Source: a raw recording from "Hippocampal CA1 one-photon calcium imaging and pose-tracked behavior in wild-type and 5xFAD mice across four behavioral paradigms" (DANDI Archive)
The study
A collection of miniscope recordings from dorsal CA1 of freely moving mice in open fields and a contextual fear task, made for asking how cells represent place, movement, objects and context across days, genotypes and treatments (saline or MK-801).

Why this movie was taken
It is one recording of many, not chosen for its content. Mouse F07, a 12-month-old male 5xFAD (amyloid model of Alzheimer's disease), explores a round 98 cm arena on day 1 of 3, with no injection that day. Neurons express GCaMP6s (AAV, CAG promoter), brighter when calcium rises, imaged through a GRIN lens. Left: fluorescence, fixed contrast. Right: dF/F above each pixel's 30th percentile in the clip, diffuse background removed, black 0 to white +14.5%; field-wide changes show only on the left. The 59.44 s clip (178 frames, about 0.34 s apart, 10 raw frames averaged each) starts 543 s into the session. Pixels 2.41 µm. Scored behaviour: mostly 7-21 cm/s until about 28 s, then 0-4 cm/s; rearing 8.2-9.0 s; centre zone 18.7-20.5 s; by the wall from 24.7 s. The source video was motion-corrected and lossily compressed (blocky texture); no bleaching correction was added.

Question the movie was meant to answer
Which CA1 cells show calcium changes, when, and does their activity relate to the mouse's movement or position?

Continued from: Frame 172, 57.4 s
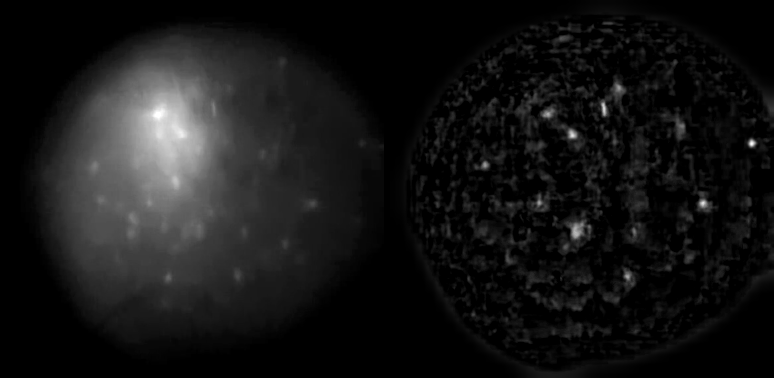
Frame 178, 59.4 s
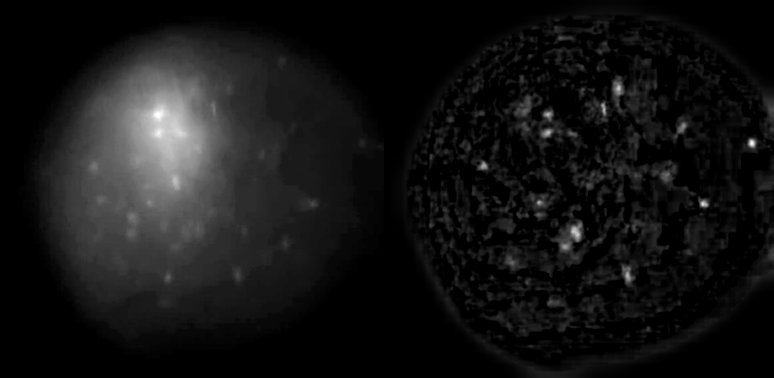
CA1 recruits another cell in the densely expressing patch, so the lull I described at 57.4 s was only a short gap in the run of bursts. A soma just below the patch's upper-side cell is barely present at 57.8 s, intense by 58.1 s and shrinking by 59.4 s. It also appears as a new spot in the raw view, so this is probably a real burst followed by calcium clearance. It lies where cells flared near 10 s, while the mouse ran, and at 43-45 s, while it was nearly still, so one neuron probably fires in both states. The previously dominant neighbour meanwhile decays almost to background, while the upper-side cell fades only slightly.

A third cell beside the mid-field pair strengthens gradually from 57.8 s next to the steadily active neighbour, probably through renewed firing, while the original mid-field soma stays weak. A diffuse signal near the neuron that dominated around 28 s rises from 58.1 s and softens by 59.4 s, perhaps from an out-of-focus cell.

The mouse remains nearly still, so one low-speed state again accommodates brief and sustained activity. Running does not gate all these cells, but a single pass cannot establish position tuning.

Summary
CA1 neurons convert synaptic input into spikes. Spikes admit calcium, which brightens GCaMP6s; here isolated transients took about 1-3 s to halve. The active cells were few and kept changing. While the mouse ran, one soma stayed strongly active from 0 s and was dimming by about 22 s. Cells at and around the densely expressing patch burst in turn, most intensely at 12.1-12.8 s. A neuron above the first soma then dominated, brightening until about 28 s and falling from then on as the mouse slowed. The diffuse light of the whole field was also about a quarter higher during running than in the first seconds of rest. Single cells did not fall silent at rest: bursts came at 31.6 s, 41.0-47.7 s, 50.7-56 s and 58.1 s. Several of these cells had already burst during the run. Two adjoining neurons fired together at 41.0 s and then separately at 52.1 and 55.5 s. Cell-specific input, sometimes shared, probably drives this turnover; its source was not measured.

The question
Partly. The movie shows clearly which somata had calcium transients and when. For movement, two answers differ. Field-wide fluorescence followed speed (r = 0.89 over 2 s bins, although slow trends and a single change of state inflate this). It also rose with speed in another session of this mouse, where rest came first (r = 0.77), and in one wild-type mouse (r = 0.79), so bleaching is not the cause. It could be neuropil and out-of-focus activity, blood flow or tissue movement. Single cells were not gated by running: several patch cells burst both on the move and at rest. The first soma was strong through wall, middle and centre visits and near baseline from the mid-thirties, which fits speed or state better than a simple wall or centre preference, but also slow drift. Place fields cannot be tested without the path and repeated visits.

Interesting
1. The same patch cells fire in both states. The cell that flared at 11.4 s did so again at 31.6 s; one active near 10 s fired again near 44 s and 58.1 s; one that flared at 21.8 s fired again at 41.0 s and 55.5 s. Replay of cells from the run is one explanation; tuning to place (place cells can encode location in stationary mice [PMC13400744]), local cues or generally excitable cells are others. Confidence is moderate that they are the same cells, low for replay. Test: demixed traces across the session, with a field-potential record of ripples.

2. Some somata stayed raised for many seconds, including the first bright soma and the neuron above it. This could be sustained firing or, in a 5xFAD mouse, impaired calcium handling or hyperactivity. Fine contrast across the field also fell by about a tenth as the mouse came to rest, which could add to slow declines in cells with a bright baseline. Confidence in the cause is low. Test: compare transient durations with wild-type littermates, and combine imaging with electrophysiology and plaque staining.

3. The thin streak at the patch border, absent at 12.8 s, grows from about 22 s, peaks at 32-40 s, weakens by 52-54 s and partly recovers. It could be a process with lasting calcium or a slow focus change; sideways drift was too small to explain it. Test: follow it in uncompressed data, with two-photon stacks and a calcium-independent fluorophore.

